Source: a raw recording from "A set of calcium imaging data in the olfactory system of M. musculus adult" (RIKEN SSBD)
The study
In vivo two-photon GCaMP imaging of the adult mouse olfactory system (sensory neurons, their axon terminals in glomeruli, and mitral/tufted cells), comparing activity during nasal airflow and during odors at several dilutions.

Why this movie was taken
It is one trial of a concentration series that also includes blank, acetophenone and other guaiacol trials. The mouse is tracheotomized and artificially sniffed, one cycle per 0.6 s (inferred). GCaMP3 reports calcium in mitral/tufted cells, probably their dendrites in glomeruli (inferred). Odor: guaiacol 1:100 (inferred from the file label). Stimulus times are not recorded; onset near 55 s is inferred from sampled trials of the series. Both panels show the same 477 x 24 µm strip, 0.66 µm per pixel. Top: fluorescence, lightly smoothed. Bottom: dF/F against the mean of 48-53 s, 4 µm blur; black no change, red +30%, yellow +80%, white +150% or more, blue -25%, cyan -50%. 211 frames, 0.104 s apart, each the mean of 3 scans, cover 48.0-69.9 s of a 73 s recording. There is no motion or bleaching correction, so shifts can mimic signal changes. The recording was not chosen for its content and may be uneventful.

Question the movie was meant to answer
Does calcium in the strip change during the trial, and if so where, when and in which direction?

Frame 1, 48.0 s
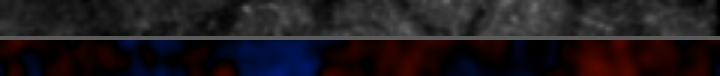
The strip probably crosses a row of glomeruli in the olfactory bulb, where sensory axons sharing one receptor type excite the apical dendrites of mitral and tufted cells. GCaMP3 in those dendrites dims and brightens with calcium, which enters through voltage-gated channels and glutamate receptors. Mottled, glomerulus-sized patches of neuropil, some with bright fine processes, are separated by darker gaps that may hold cell bodies or vessels. Each sniff normally delivers odor in a pulse, and in other work airflow alone also drives the bulb, because sensory neurons respond to pressure changes in the nose (PMC8007577). Periglomerular and short-axon cells add inhibition, so a glomerulus can fall as well as rise. The experiment asks how guaiacol, at a fairly high concentration, changes this airflow-paced activity.

For now the network is in its pre-odor state, but it is not silent. One patch roughly 55 µm wide, within the size range of a mouse glomerulus (PMC12686850), sits 5-10% below its own baseline mean, while some other patches are slightly above theirs. Because these shifts fill whole patches, they probably reflect glomeruli at different phases of sniff-coupled activity; a single frame cannot exclude movement or noise. Recurrence at about 0.6 s would support the sniffing explanation.

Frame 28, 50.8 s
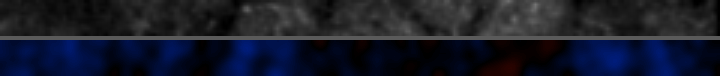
The artificial sniffs are pacing the mitral/tufted dendrites before the expected odor onset: in most patches calcium rises and falls every 0.6 s, with no lasting change. The rhythm is clearest near both ends of the strip, where calcium peaks close to 48.1, 48.7, 49.3, 49.9 and 50.5 s and swings about 5-8% either side of its mean. The patch that began below its mean keeps the same rhythm, roughly 0.05 s behind the opposite end. It reaches about 10% above its mean at 49.4 and 50.5 s and dips again at 50.8 s, a trough most of the strip shares. Recurrence at the sniff period supports airflow-driven input to these glomeruli.

Its central neighbour is less regular: it drifts from about 8% above its mean at 48.1 s to slightly below by 49.6 s, then returns, probably slow excitability or spontaneous input added to weak pacing.

The fine processes hold their positions, which argues against lateral movement. A depth pulsation at the same rate could contribute, but the wedge-shaped neuropil between two dark gaps barely swings, so a uniform one is unlikely.

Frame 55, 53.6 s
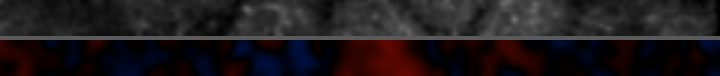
The mitral/tufted dendrites are still in pre-odor activity, and airflow pacing continues cycle after cycle. Near the ends of the strip, calcium peaks close to 51.1, 51.7, 52.3, 52.9 and 53.5 s, one sniff apart, with troughs midway. The shared rise at 51.8 s is one such peak: most patches reach only about 5-10% above their means, with 10-15% along the fibrous edge of the central patch, and they are back at or below their means by 52.0 s. The fine processes stay in place.

The glomeruli do not follow the cycle equally. The bright-rimmed glomerulus swings from about 10% below its mean at 52.7 s to 10% above at 53.0 s, while the dim patch on its other side peaks near 10% at 52.3 s. At 53.6 s the central patch is still raised after the other patches have passed their peak at 53.5 s. Glomeruli therefore probably differ in the strength or timing of airflow input, or in local inhibition, while slower spontaneous changes ride on top.

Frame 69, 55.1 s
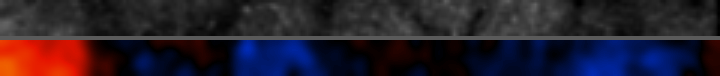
A glomerulus at one end of the strip abruptly switches on, probably the first guaiacol response. Its mitral/tufted dendrites are near their mean at 55.0 s, then reach about 30-45% above it by 55.1 s, far outside their earlier range of about 8% either way. The rise fills about 60 µm and stops at a sharp edge, as expected if one receptor's sensory axons release glutamate onto dendrites sharing that glomerulus and calcium enters. Its timing fits the inferred onset, but one sampled moment cannot yet separate odor from a spontaneous burst.

The other glomeruli do not join. The bright-rimmed one has fluctuated between about 5% and 15% low since 53.8 s, so its dip precedes the response and is not evidence of odor-evoked inhibition. The patches at the opposite end are about 10% low at 55.1 s. This falls in the low part of their sniff cycle and is only slightly deeper than earlier troughs, so brief inhibition is possible but not shown. The central patch peaks at 53.6, 54.2 and 54.7 s, about one sniff cycle apart, supporting airflow pacing, then fades before the response begins.

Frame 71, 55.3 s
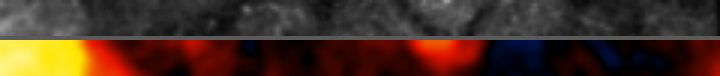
The guaiacol response is probably recruiting a second glomerulus while the first keeps building. In the end glomerulus, the mitral/tufted dendrites climb to roughly 80-110% above their mean within 0.2 s, a continued rise that makes a passing fluctuation less likely. The wedge-shaped glomerulus between two dark gaps stays near its mean at 55.2 s, then reaches about 30-50% by 55.3 s. Its raw fluorescence brightens while neighbouring processes hold position, which argues against lateral movement.

The roughly 0.2 s lag may mean its sensory axons carry a less guaiacol-sensitive receptor and reach threshold later, though slower local circuitry could also delay it. A weaker rise now extends about 25 µm past the first glomerulus's sharp edge, through adjoining dendrites or scattered fluorescence.

The bright-rimmed glomerulus recovers from 10-15% low to near its mean, as do most patches at the opposite end, while the one beside the wedge stays slightly low. No odor-evoked inhibition is evident yet.

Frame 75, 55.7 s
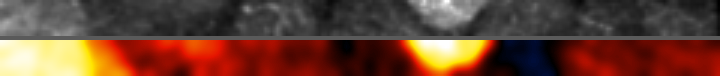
The guaiacol response builds in a second step, probably as the next sniff delivers more odor. In the wedge-shaped glomerulus, the mitral/tufted dendrites reach about 50-60% above their mean by 55.4 s, hold there until 55.5 s, then jump to 130-150% at the core by 55.7 s. The end glomerulus also levels off near 98% before climbing past 100% from 55.6 s. This second rise follows the first by 0.4-0.5 s, a little under one 0.6 s cycle, and GCaMP3's decay would let successive calcium pulses stack. The wedge now matches or exceeds the end glomerulus, so its later start need not mean a less guaiacol-sensitive receptor, as I suggested.

The patches at the opposite end rise together to about 16% only at 55.7 s. This already exceeds their pre-odor sniff peaks, which stayed below 10%, but one rise cannot separate weak odor drive from a change in airflow when the odor line switches. The patch between them and the wedge stays only about 3-5% low. Lateral inhibition through periglomerular or short-axon cells could hold it down, but its dip is small and was already present at 55.3 s.

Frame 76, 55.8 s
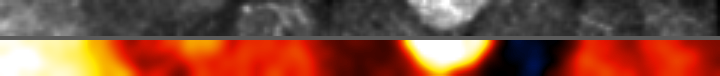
The second odor-period sniff now probably engages weaker glomeruli as well as the two strong responders. In the bright-rimmed glomerulus, the mitral/tufted dendrites go from about 15% above their mean to roughly 35% within 0.1 s. Its rim processes brighten in place, arguing against lateral movement. A small patch between it and the end glomerulus reaches about 50-60%, and the patches at the opposite end roughly 30-35%. These levels are about three times the pre-odor sniff peaks, so ordinary airflow pacing no longer explains them. Weak guaiacol drive is probably adding to the airflow-paced input. Some of the opposite-end rise could still come from the switch of air streams, because those patches also rise once, to about 20%, near this time in the blank trial.

The wedge core passes the 150% display ceiling, and the end glomerulus approaches it, so their further growth is partly hidden.

The patch beside the wedge stays within about 5% of its mean, and the one on the wedge's other side barely rises. This unevenness argues against a uniform depth shift and is compatible with local inhibition or simply weak input.

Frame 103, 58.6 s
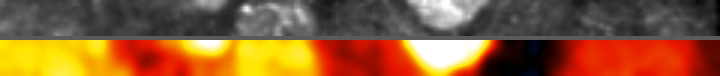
The guaiacol response now diverges between glomeruli: the first to respond fades while slower ones build, and each sniff adds a pulse. In the end glomerulus, the mitral/tufted dendrites stay near 135-150% until 56.4 s, then decline to about 70-85% by 58.6 s. Receptor adaptation, synaptic depression or presynaptic inhibition of its sensory axons could weaken its drive. Odor offset is a less likely cause, because the bright-rimmed glomerulus climbs meanwhile from about 40% to 80-90% by 57.2 s and mostly holds. The small patch between them reaches about 150%. These two are slow to build; successive sniffs probably summed, perhaps through a slower receptor or local excitation.

The opposite-end patches swing between about 35% and 50% every 0.6 s, so odor has raised both their level and their pulses. The end glomerulus now peaks about 0.14 s before them, whereas before odor it peaked slightly after, suggesting that odor input shifts its place in the sniff cycle. The patch between the bright-rimmed glomerulus and the wedge grows sniff by sniff, its peaks rising from about 14% at 56.0 s to 37% at 58.3 s. The wedge's raw fluorescence holds high with only small sniff pulses. Beside the wedge, calcium remains near baseline, so the recruitment stays selective.

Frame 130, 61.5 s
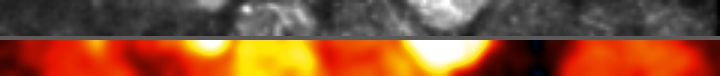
The glomerulus that responded first is losing its guaiacol response while the others hold or grow, so odor offset still looks unlikely. In the end glomerulus, the mitral/tufted dendrites fall, with a pulse at each sniff, from about 70-85% above their mean to roughly 60% by 59.1 s, 40% by 60.5 s and 15-35% by 61.5 s, lowest at the outer edge. Receptor adaptation or presynaptic inhibition probably weakens this one input. The narrow neuropil just past its inner edge still holds about 45%, so that signal is not merely scattered light.

The patch between the bright-rimmed glomerulus and the wedge is instead recruited more strongly by successive sniffs: its peaks climb from about 45% at 59.0 s to 66% at 60.7 s, then slip to about 50% at 61.4 s. Between pulses it drops to about 25-35%, so its dip at 60.5 s is the trough of one cycle. The fibrous neuropil beside the wedge peaks near 95% in step with this patch, while the wedge stays flat, so it probably belongs to the growing response.

The bright-rimmed glomerulus stays near 75-90%, the small patch at about 150%, and the wedge's raw fluorescence stays high with little decline. Since neighbouring dendrites lose much of their signal between sniffs, this plateau probably needs calcium entry renewed by each sniff. The neuropil on the wedge's other side stays within 10% of baseline.

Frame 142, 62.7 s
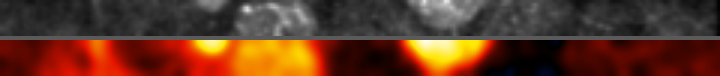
The guaiacol response is now declining across several glomeruli together, so the odor has probably begun to clear. The patch between the bright-rimmed glomerulus and the wedge loses calcium fastest: its mitral/tufted dendrites drop from about 40% above their mean to 15-20% by 61.9 s, and lie below 10% from 62.2 s. The opposite-end patches fall from about 40% to 10%, still pulsing with peaks near 61.8 and 62.4 s, one sniff cycle apart. The strong responders decline more slowly: the wedge core and small patch drop below the display ceiling to roughly 105-125%, and the bright-rimmed glomerulus eases from about 80% to about 60%.

Residual odor still binding sensitive receptors, or slow calcium clearance after strong activity, could explain that lag. The wedge dips to about 87% at 62.3 s and rebounds to about 110% by 62.5 s, which favours renewed input over clearance alone. Processes stay in place, and such unequal falls fit a uniform depth shift poorly. The end glomerulus keeps swinging between about 15% and 29% with little net change, so its earlier loss remains better explained by adaptation or presynaptic inhibition.

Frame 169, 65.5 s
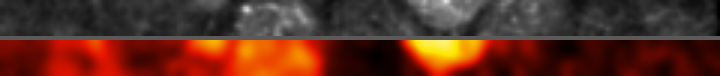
The network is settling unevenly back toward pre-odor activity, with the strong responders keeping a guaiacol after-response that is itself paced by the sniff. In the wedge, the mitral/tufted dendrites no longer hold a steady level: averaged over each cycle they slip from about 100% above their mean to 85%, while swinging between about 65% and 100% at close to the 0.6 s period. The small patch falls from about 110% to 60%, and the bright-rimmed glomerulus from about 60% to 50%. A wedge that refills after each dip must be receiving new input, so slow calcium clearance alone is unlikely. Odor retained in the mucus and released or sampled again with each airflow cycle is the simplest source; self-sustaining dendritic excitation would need another timing signal.

The opposite-end patches sink in steps to a cycle average of about 5%, with small peaks at 64.3, 64.8 and 65.4 s. The wedge peaks near 64.6 and 65.2 s, about half a cycle away, so airflow timing reaches these two regions in opposite phase. The end glomerulus pulses between about 10% and 27%, peaking about 0.1 s before the opposite end, so its response is neither gone nor rekindled.

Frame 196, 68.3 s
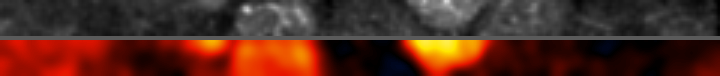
The network has reached a slow after-phase in which the strong guaiacol responders keep most of their remaining calcium and the 0.6 s airflow rhythm runs through the strip. In the wedge, the mitral/tufted dendrites still swing between about 63% and 101% above their mean, with the cycle average easing only from about 85% to 80%. The bright-rimmed glomerulus stays near 40-55%, and the small patch near 60%. Repeated refilling of the wedge supports continued drive, probably from retained odor that each airflow cycle brings back to the receptors. Odor still arriving cannot be excluded, since offset was not recorded.

The end glomerulus swings between about 8% and 26% with peaks near 65.9, 66.5, 67.1, 67.7 and 68.2 s. The opposite-end patches swing about 5-8% around their pre-odor mean, peaking roughly 0.1 s later in each cycle. The wedge peaks about half a cycle away from them. These out-of-step changes therefore share one rhythm, with each glomerulus at its own sniff phase, set perhaps by receptor kinetics or local inhibition. Phase differences this stable fit a uniform depth pulsation poorly. The opposite-end dips are no deeper than pre-odor ones, so they are not clear post-odor inhibition.

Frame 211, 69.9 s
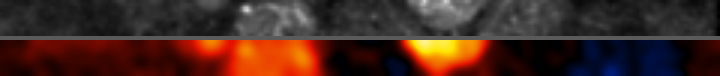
The strong guaiacol responders still hold their after-response as the record ends, and the sniff rhythm rides on it. In the wedge, the mitral/tufted dendrites peak near 100% above their mean at 68.8 s and make a weaker peak of about 75% at 69.4 s. They then fall to about 50% at 69.7 s and regain about 80% by 69.9 s. A rebound that quick means calcium is not simply draining away, while the lower cycles suggest the drive is weakening. The bright-rimmed glomerulus ends near 45% and the small patch near 50%.

The opposite-end patches rise slightly at 69.1 and 69.7 s and dip about 5% at 69.4 and 69.9 s, one sniff cycle apart. They peak as the wedge falls, which fits glomeruli held at different sniff phases by receptor timing or local inhibition; a uniform depth movement would not produce opposite changes, though uneven movement could. The end glomerulus swings between about 8% and 27%, so its average stays above the pre-odor level.

Overall, calcium rises selectively from about 55 s and outlasts the main response strongly in three glomeruli and weakly in the end one, without clear sustained odor-evoked inhibition.

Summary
Sensory axons sharing one receptor type converge on each glomerulus and excite mitral/tufted dendrites, where GCaMP3 probably reports calcium entry. Before odor (48.0-55.0 s), most patches swing about 5-10% around their means every 0.6 s, the inferred sniff period, so airflow probably paces them. At 55.1 s the end glomerulus switches on, and the wedge-shaped one follows by 55.3 s. A second step around 55.6-55.8 s takes the wedge to the 150% ceiling, while weaker rises appear elsewhere. Glomeruli then diverge: the end one fades from about 140% at 56.3 s to 15-35% by 61.5 s, probably through adaptation or presynaptic inhibition. The bright-rimmed one reaches 80-90% by 57.2 s and holds, and the patch between it and the wedge grows sniff by sniff to 66% at 60.7 s. From about 61.5 s most responses decline together, suggesting odor clearance. At the end the wedge still swings between about 50% and 100%, the bright-rimmed glomerulus and small patch stay near 45-50%, and the end glomerulus averages nearly 20%. The opposite-end patches are back to their pre-odor rhythm.

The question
Yes: calcium rises, selectively by glomerulus. It starts at 55.1 s in the end glomerulus, spreads by 55.8 s to the wedge and more weakly to others, declines from about 61.5 s, and persists in several glomeruli at 69.9 s. The blank trial keeps the 0.6 s rhythm but shows no sustained rise, only one brief peak of about 20% in the opposite-end patches near 55.7 s; the 1:300 guaiacol trial repeats the main pattern. This supports attributing the rise to guaiacol, although onset is inferred and this dilution has one trial. The neuropil beside the wedge stays within about 5% of baseline for most of the odor period, yet it exceeds 120% in both acetophenone trials, so it can respond and its silence here is odor-specific. No sustained decrease is seen here, although acetophenone lowers the opposite-end patches by about 10% in the same strip, so such a decrease would be detectable. Lateral movement is not evident; depth movement is not excluded.

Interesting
1. Odor appears to shift when a glomerulus fires within the sniff. The end glomerulus lags the opposite-end patches by about 0.05 s before odor but leads them by about 0.14 s during it and 0.13 s afterward. The 1:300 trial repeats the shift and the blank does not. Receptor kinetics or local inhibition could set the phase. The shift is fairly secure, although frames are 0.1 s apart; recording airflow with faster scans and changing sniff rate would test it.

2. The end glomerulus responds first yet fades while others hold or climb, and it fades further at 1:100 than at 1:300. In other work, glomerular habituation after a 30 s odor arose mainly in the sensory neurons (PMC4585128), so receptor adaptation is plausible, but presynaptic inhibition remains possible. Imaging sensory axons and dendrites together, with and without GABA-B blockade, would separate them.

3. The wedge outlasts the odor and is refilled about every 0.6 s, in opposite phase to the opposite-end patches. It returns to baseline after acetophenone, so persistence is not a fixed property of this glomerulus or of GCaMP3. Retained guaiacol sampled again by each airflow cycle is the simplest source; confidence is moderate, since odor offset is unrecorded. Measuring odor with a photoionization detector, stopping airflow after the odor, and recording longer would test this.

